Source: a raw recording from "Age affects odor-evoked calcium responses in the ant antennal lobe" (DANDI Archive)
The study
The authors image odour-evoked calcium in the antennal lobe of living clonal raider ants (Ooceraea biroi) about two weeks old (nurse-like) or two months old (forager-like), to ask whether odour coding differs with age. Ants received five general odorants, two alarm pheromones or paraffin oil solvent; odours were at 3% or 48%.

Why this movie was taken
It is one of many recordings in that collection, not chosen for what it shows. A 61-day-old worker was given 3% ethanol, a general odorant, triggered from 2.4 to 7.4 s. GCaMP6s reports calcium in Orco-positive olfactory sensory axons in the glomeruli (two-photon). Right antennal lobe; up is lateral, right anterior, though the picture may be rotated or mirrored. Top row: mean of 4 planes 25-70 µm deep; bottom row: mean of 4 planes 85-130 µm deep. Left: fluorescence; right: dF/F against the first 3 volumes (dark grey no change, brighter a rise, black a fall). 40 volumes, 1.21 s apart, 0 to 47.18 s; 0.385 µm per pixel. Only 8 of 33 planes are used, so some glomeruli are missed. Planes are aligned in x and y only; depth motion can cause flicker or mottling, and bleaching is uncorrected.

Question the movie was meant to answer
Does calcium in the glomeruli change when this older ant is given 3% ethanol, and if so where, when and for how long?

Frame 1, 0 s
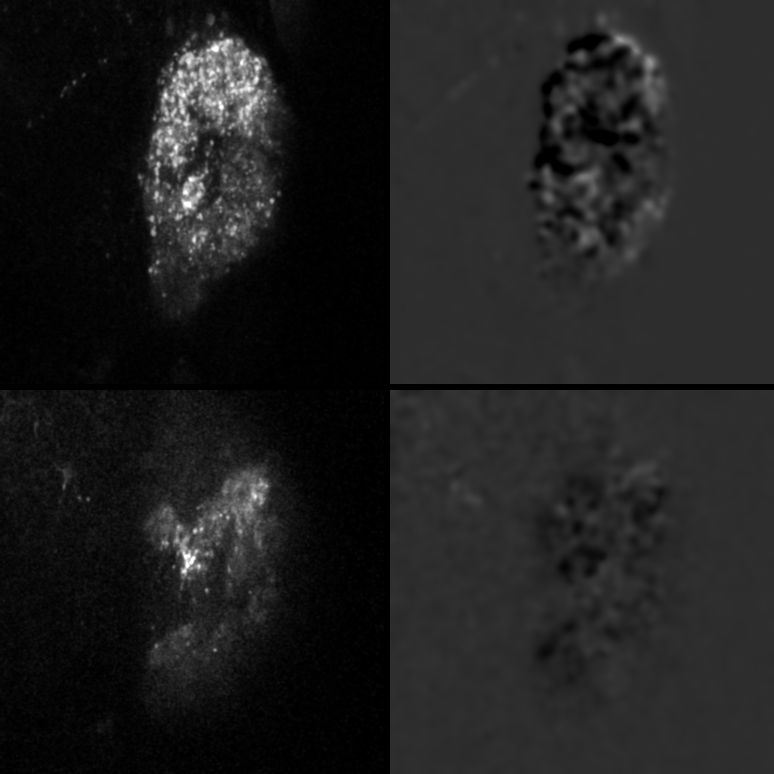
The axon terminals of Orco-positive olfactory sensory neurons fill this antennal lobe. Each neuron runs from the antenna to one glomerulus, where, in insects generally, neurons sharing a receptor converge and synapse onto projection and local neurons. When an odorant opens the receptor-Orco channels, spikes reach these terminals, calcium enters through voltage-gated channels and drives transmitter release, and GCaMP6s brightens. The signal therefore reports sensory input to the lobe, not its output. The experiment asks which glomeruli, if any, 3% ethanol recruits in an older, forager-like worker.

The lobe is now in its pre-odour state, 2.4 s before the trigger. Resting GCaMP6s outlines densely packed, punctate terminals in the shallow planes, including a compact, brighter cluster that is probably one glomerulus. In the deeper planes, the labelled axons are sparser, with a bright branching focus that may be axons entering or sorting among glomeruli, and dimmer neuropil elsewhere.

The terminals show no glomerulus-shaped calcium rise. The dF/F map is a fine mosaic of falls and rises, strongest in the shallow lobe, with falls along the posterior edge and rises along the anterior one. That pairing suggests that the tissue shifted slightly relative to the three-volume baseline, rather than neurons being inhibited. A real response must therefore stand out as a coherent, sustained rise filling a glomerulus whose anatomy stays the same, because displaced tissue could also look coherent.

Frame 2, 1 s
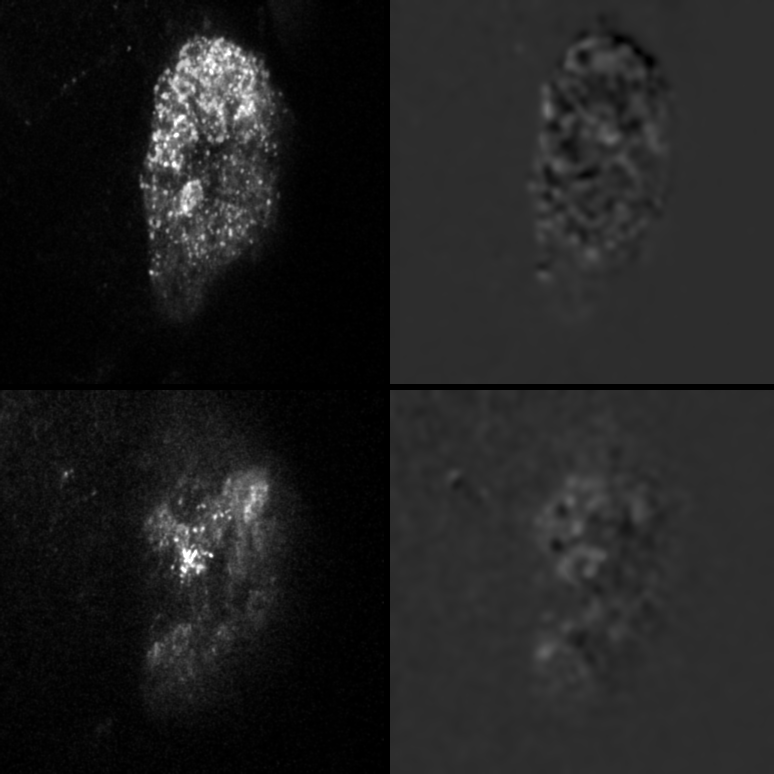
The sensory terminals are still at rest, about 1.2 s before the trigger, and no glomerulus has gained a coherent calcium signal. In the shallow lobe, the mosaic of falls and rises has weakened, and the edge that read as a fall now carries faint rises. In the deeper neuropil, several patches that were below baseline, including one beside the bright axon focus, now sit slightly above it. Such reversals are expected when the tissue settles and each volume is compared with an average that includes it, so they do not show that axons were inhibited and then excited.

The anatomy supports this: the deep branching focus now appears as a cluster of separate puncta, and the compact shallow glomerulus has a slightly different outline. Axons do not rearrange in a second, so the lobe has probably shifted in depth, bringing neighbouring terminals into focus. Weak spontaneous firing could add to the flicker but cannot be separated here.

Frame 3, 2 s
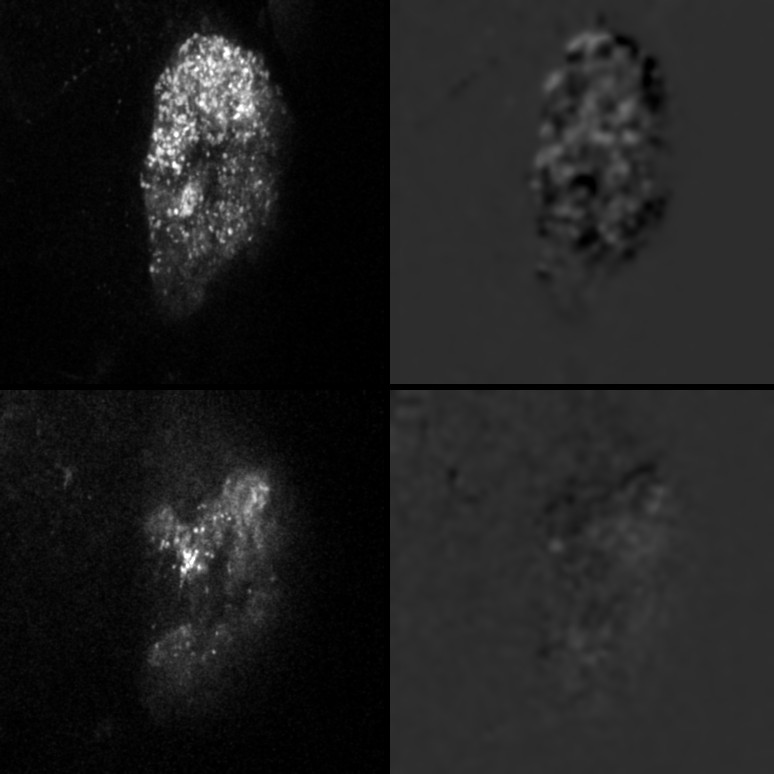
The sensory terminals are still effectively at baseline. This volume is taken just as the odour is triggered, and ethanol must still reach the antenna, open receptor channels and send spikes to the lobe before GCaMP6s can brighten. No glomerulus fills with a coherent calcium rise.

The shallow lobe's mosaic has strengthened again, with falls along its anterior edge and a dark patch at the border of the compact bright glomerulus, whose outline has also changed. Deeper, a thin fall traces the edge of the bright anterolateral neuropil, with a faint, diffuse rise beside it. These border-hugging changes fit continued tissue shift better than inhibition or excitation of axons. The diffuse deep rise is worth following, but it is no larger than the earlier flicker.

This is also the last baseline volume, so pre-odour movement is built into the reference for every later measurement.

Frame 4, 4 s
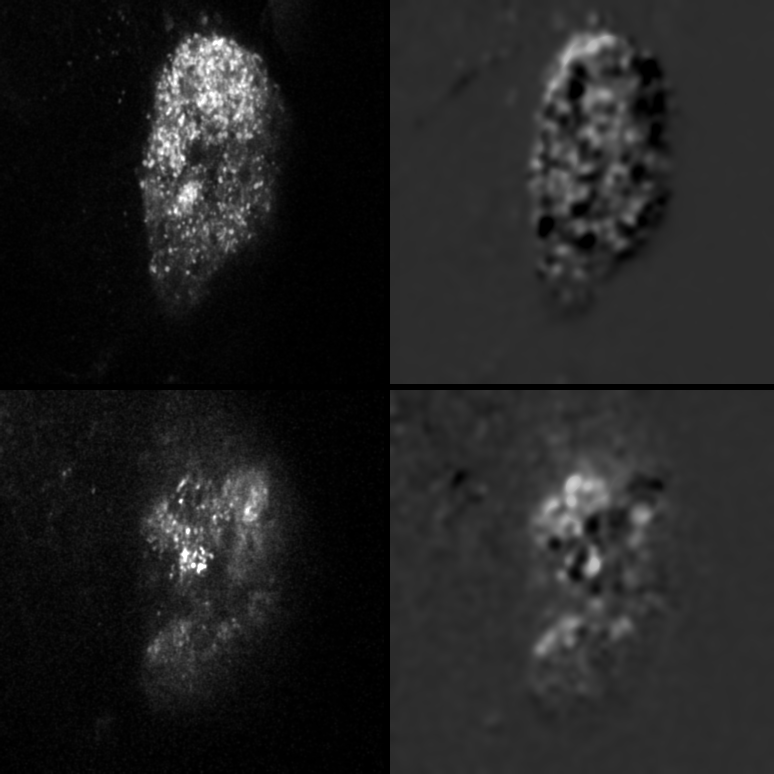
The antennal lobe has shifted abruptly about 1.2 s after the odour trigger, and any early ethanol response is mixed with that movement. In the deep planes, terminals lateral to the bright axon focus now show strong clustered rises, about 65% on average, but the fluorescence there has changed from dim neuropil to distinct puncta and a short bright row resembling the shallow terminals. The axon focus has lost its branched shape and splits into adjacent rise and fall, and the anterolateral neuropil pairs a fall along its margin with a rise just inside. Calcium entry would brighten terminals in place, so these changes are better explained by different tissue entering the imaged planes.

The posteromedial neuropil also brightens, in a strip near the posterior edge and in patches running anteriorly, by roughly 25 to 40%. Its outlines change less than those of the lateral terminals, so it is the region to follow for a response.

In the shallow lobe, terminals rise along the lateral rim and fall along the anterior edge, again without filling a glomerulus.

The timing would suit sensory input, so a real deep response cannot be excluded. The ant may have moved on sensing the odour, but that is a guess. If displacement is responsible, the same rises should return whenever the same anatomy does, with or without odour.

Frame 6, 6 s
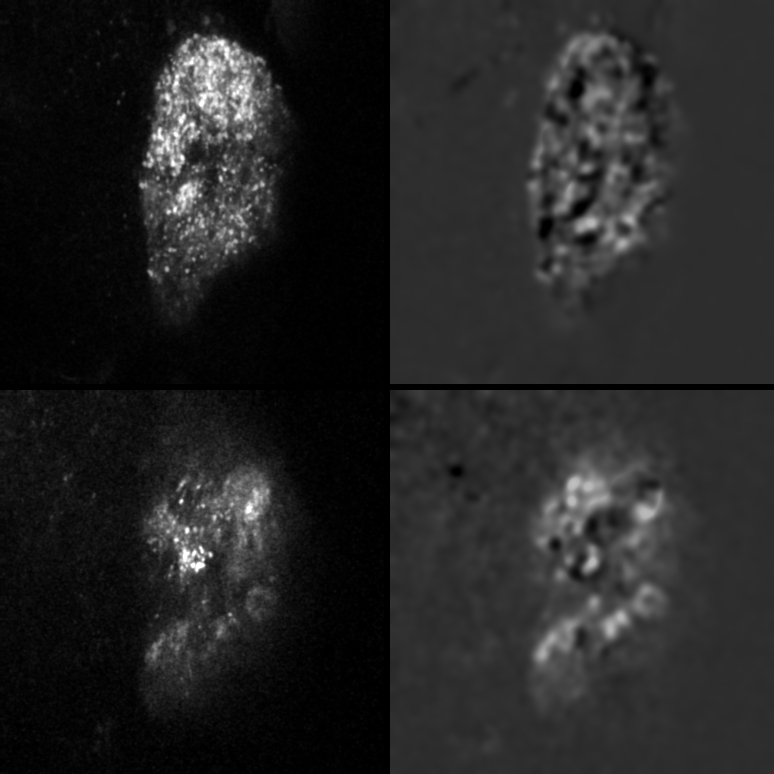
The antennal lobe moves again while the odour is still on, and no glomerulus yet shows a clear ethanol response. The deep terminals lateral to the axon focus brightened further at about 5 s and have now partly dimmed, together with a haze beyond the labelled neuropil. Receptor adaptation could cut calcium input this early, but shared dimming with unlabelled surroundings fits a change of depth better.

The posteromedial rise seen at 4 s has instead grown with each volume, to about 60% above baseline. It now forms a chain of rises running toward the anterior edge and ends in a ring that was only faint before. The ring is probably a glomerulus with terminals concentrated at its rim, as in honeybees (PMC4148592). Calcium entering those terminals could reveal it, and the growth during the pulse makes the chain and ring the best candidate response so far. However, the rise is not confined to one glomerulus: the crescent inside the anterolateral neuropil strengthens too, the shallow anterior falls weaken and shallow medial patches turn to rises, leaving the whole lobe brighter. Such lobe-wide change favours new tissue entering the planes. Whether the ring returns with the same anatomy after the odour will help to decide.

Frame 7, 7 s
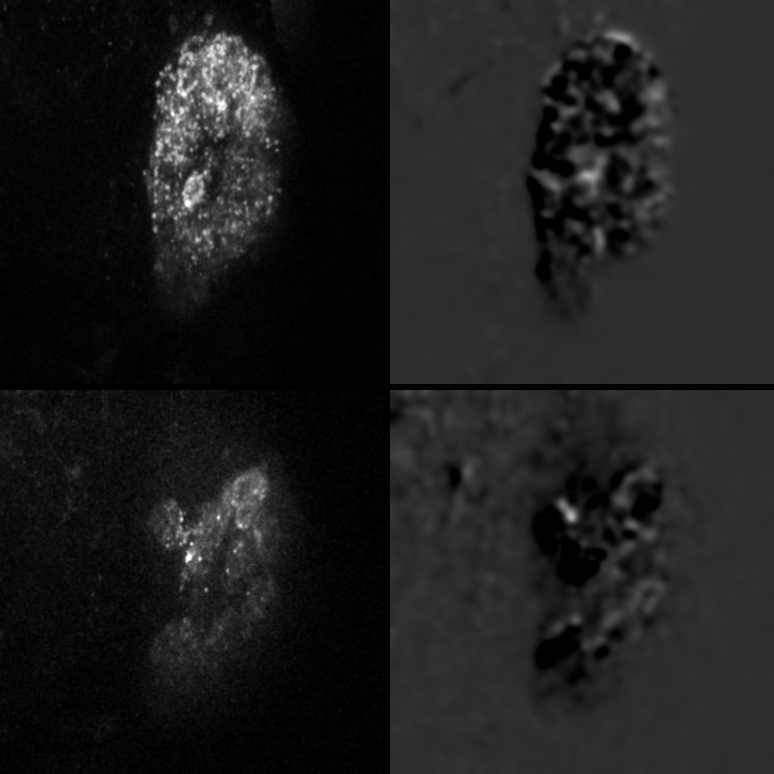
The antennal lobe shifts strongly again, near the end of the odour pulse, and removes most of the deep rises before they can be tested as an ethanol response. The terminals posterior to the axon focus, the focus itself and the posteromedial neuropil now fall well below baseline. Odour inhibition can lower sensory-neuron calcium, but here the anatomy changes too: the crowded puncta give way to smoother, rounded glomerular outlines, as if the planes now cut a different depth. The anterolateral crescent also reverses, its rise becoming a fall.

In the shallow lobe, falls spread widely while the compact glomerulus sharpens into an oval with a bright rim, much as it looked at 0 s. The fine pattern of terminals around it also matches that first volume better than any other so far, so the lobe has moved back toward a position it held before the odour. A small streak beside the axon focus brightens, but too narrowly to be a filled glomerulus. The deep anteromedial ring persists, weaker, and remains only a tentative candidate. Because displacement itself reverses within a second, fading after offset will not by itself establish a calcium response.

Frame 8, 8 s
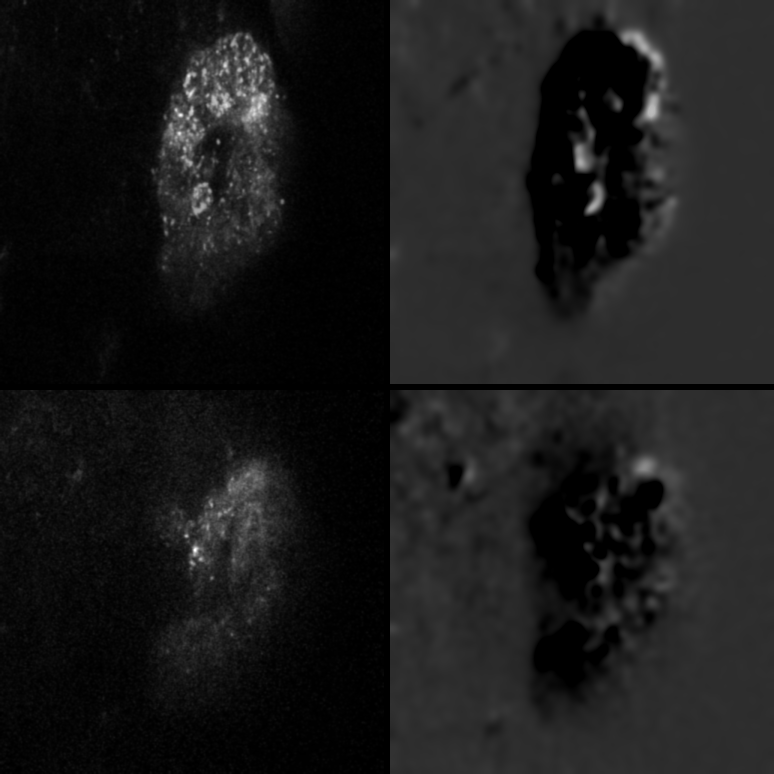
The antennal lobe makes its largest shift yet, about 1 s after the odour ends, and the collapse in GCaMP6s signal is better explained by that movement than by silenced sensory axons. In the shallow lobe, falls cover nearly everything but the anterior rim. The compact glomerulus has slid about 3 µm anteriorly and a similar distance medially since 7 s, opened into a hollow ring, and gained a rise only along its leading side. The terminal-poor core beside it has widened, and a second rounded cluster emerges laterally. Losing calcium would dim these terminals in place, not redraw them.

The deep neuropil also blurs and darkens, most strongly posteriorly. Together these changes suggest that both sets of planes now cut deeper tissue, the reverse of the 4 s shift. Post-odour suppression of firing could contribute but cannot be separated.

The deep anteromedial ring is no longer distinct and the streak is gone. Because the tissue changed as they vanished, their loss does not support an ethanol response. The isolated rise at the deep anterolateral tip is probably also displaced tissue.

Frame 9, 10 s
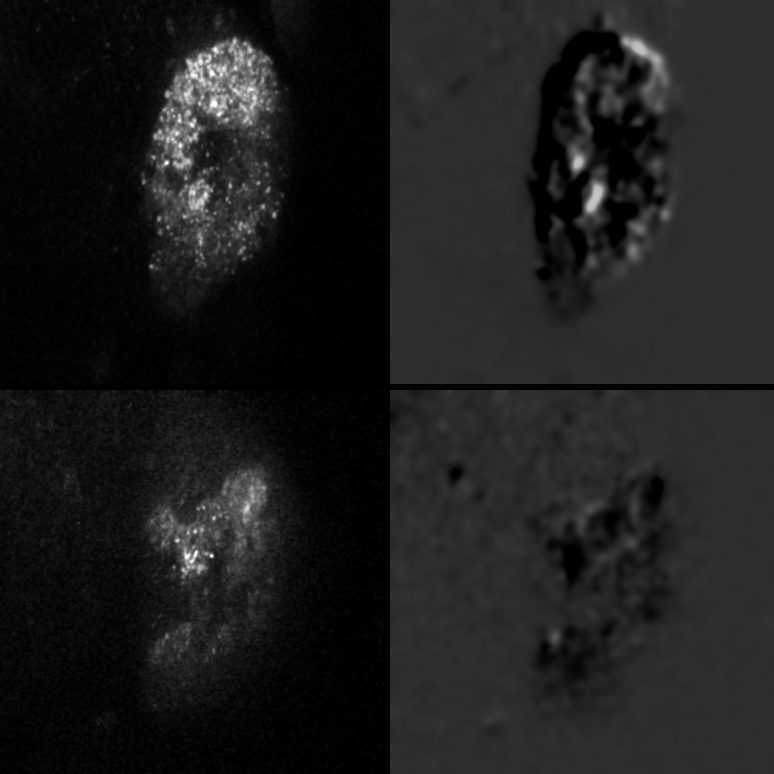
The deep antennal lobe springs back almost to its earlier position about 2.3 s after the odour ends, and GCaMP6s signal there recovers as the anatomy returns. The broad deep fall lifts within one volume, the axon focus is again a tight group of bright puncta, and the rounded anterolateral and posteromedial neuropil reappear. Rebounding axons would brighten in place, so this supports the displacement reading of the 8 s collapse, although some post-odour suppression could have been hidden in it.

The shallow lobe lags well behind. Its compact glomerulus still sits nearly 4 µm anterior of its baseline place, after a peak displacement of almost 5 µm, and the lobe remains about 16% dimmer than baseline. The terminals regain a denser texture, yet strong falls persist along the posterior edge and through the centre, with rises along the anterolateral rim, as expected of tissue that is still displaced. The compact glomerulus fills in, but its rise remains a narrow strip on the anterior side, so displacement still explains it better than lingering calcium. The lobe is therefore deforming or tilting, or the planes of one volume caught different moments of a fast return. The deep anterolateral rise has vanished, and no glomerulus shows a sustained ethanol response.

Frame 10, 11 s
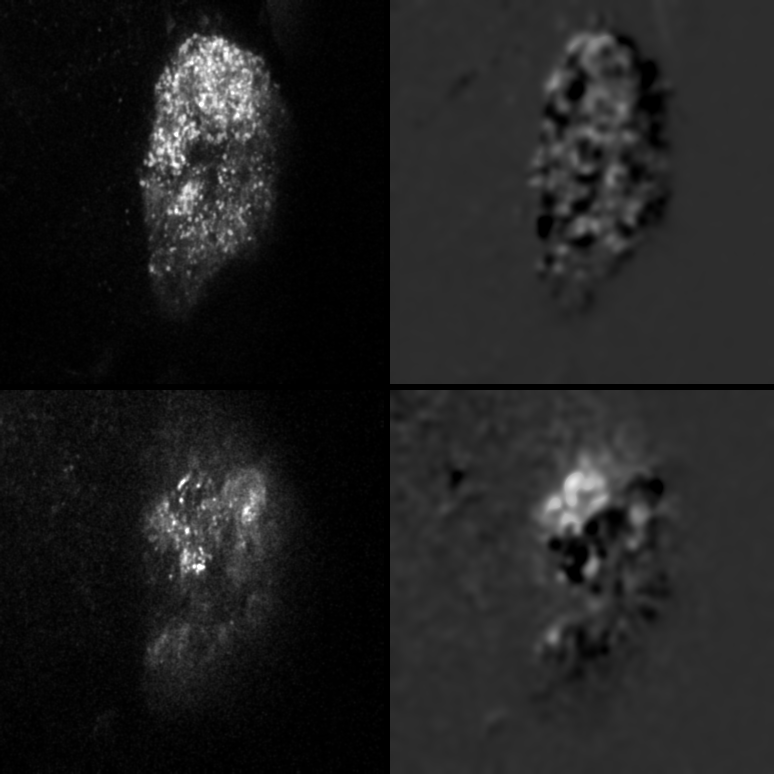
The antennal lobe overshoots its recovery and now resembles its 4-5 s state, although the odour ended about 3.5 s ago. In the deep planes, terminals lateral to the axon focus again show strong clustered rises, where distinct puncta and short curved rows replace dimmer neuropil within one volume. Falls border them anteriorly and medially, the axon focus again splits into adjacent rise and fall, and a haze of rise spreads beyond the labelled terminals. Tissue that normally lies shallower has probably entered these planes. The pattern's return without odour weakens the case that its first appearance was ethanol-driven, though an odour-offset response, known in some insect sensory neurons, cannot be excluded.

The shallow lobe has slid back posteriorly. Its broad posterior falls lift into a fine mosaic, the anterolateral rise becomes a fall, and the compact glomerulus loses its anterior strip of rise. That strip therefore reflected displacement rather than lingering calcium.

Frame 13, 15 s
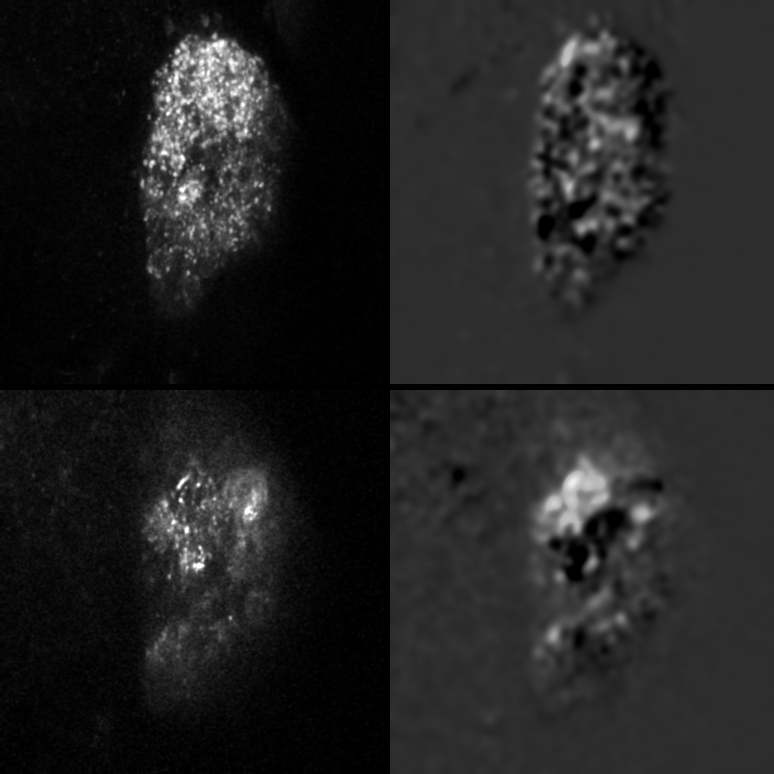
The antennal lobe settles after its rapid swings and holds a displaced position for about 3.6 s. Deep terminals lateral to the axon focus keep nearly the same strong rises, 4 to 7 s after the odour ended, and the bordering falls hold too. Persistence alone does not decide the cause, because calcium responses in fly sensory axons can outlast an odour (PMC5960692). However, prolonged calcium would not explain the matching falls or the changed anatomy, so displaced tissue remains the better reading.

Slower drift continues. The anterolateral neuropil regains a marginal fall with a strengthening rise inside, much as at 6 s, and posteromedial falls give way to a chain of rises running anteriorly. That chain partly recalls the 6 s candidate, with only a faint trace of the ring, which weakens its link to ethanol. In the shallow lobe, the compact glomerulus changes from a streak to a rounder outline while falls deepen at its border, and small rises gather anterolaterally without filling a glomerulus.

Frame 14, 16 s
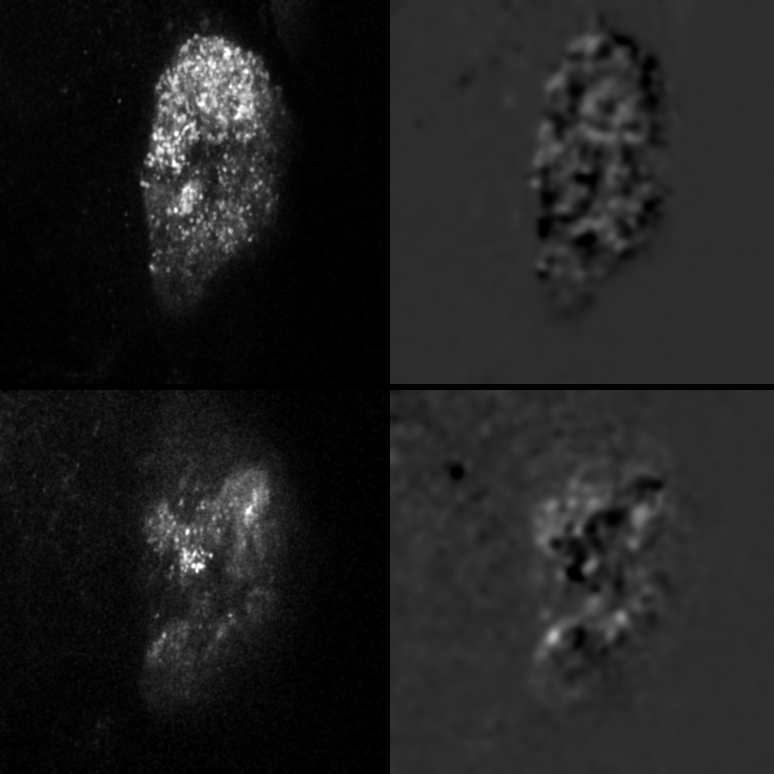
The antennal lobe slips back toward its baseline depth about 8.5 s after the odour ended, and the strong deep rise lateral to the axon focus largely collapses within one volume. GCaMP6s could fade this fast if sustained firing stopped, but the bright curved rows of terminals disappear while the axon focus regathers into a tight cluster of puncta and the falls around it shrink. Loss of calcium would not restore that anatomy, so shallower tissue has probably left the deep planes.

The deep return is partial: the anterolateral neuropil keeps its marginal fall and inner rise, and the posteromedial chain persists with a brighter spot at its posterior end. The shallow lobe returns further. Its terminals all but recover the arrangement of 2 s, with the core wide and the compact glomerulus long again. The lobe may therefore deform or tilt rather than move as one block.

With that shallow anatomy restored, the mosaic weakens and no glomerulus stays bright, so the shallow lobe holds no lasting trace of the odour. A faint ring appears among the lateral terminals, perhaps a glomerular outline, but it is no stronger than earlier flicker and comes too late to be credited to ethanol.

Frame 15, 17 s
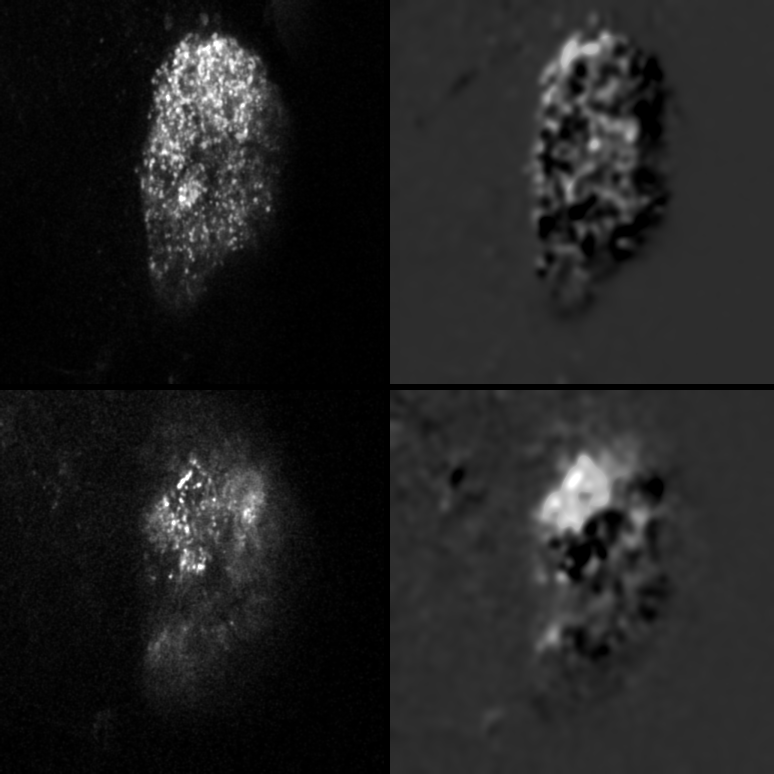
The antennal lobe lurches again about 9.5 s after the odour ended, undoing the brief return at 16 s. Deep terminals lateral to the axon focus now show a solid, strong GCaMP6s rise, but a bright curved row and new puncta have appeared where neuropil was dim. At the same time the axon focus loosens and falls deepen around it, and the anterolateral neuropil blurs. Shallower tissue has probably re-entered these planes, as at 4 and 11 s.

The shallow lobe changes in step: terminals fill much of the terminal-poor core, the compact glomerulus shortens and rounds, and a rise along the lateral rim opposes widespread anterior and medial falls. A local burst of firing could add to the deep rise, but would not explain these changes.

The rise is now larger than at any time during the odour, about 150% above baseline, and its recurrence so long after ethanol further weakens the 4 s rise as an odour response. It may reflect repeated body or muscle movement, a guess.

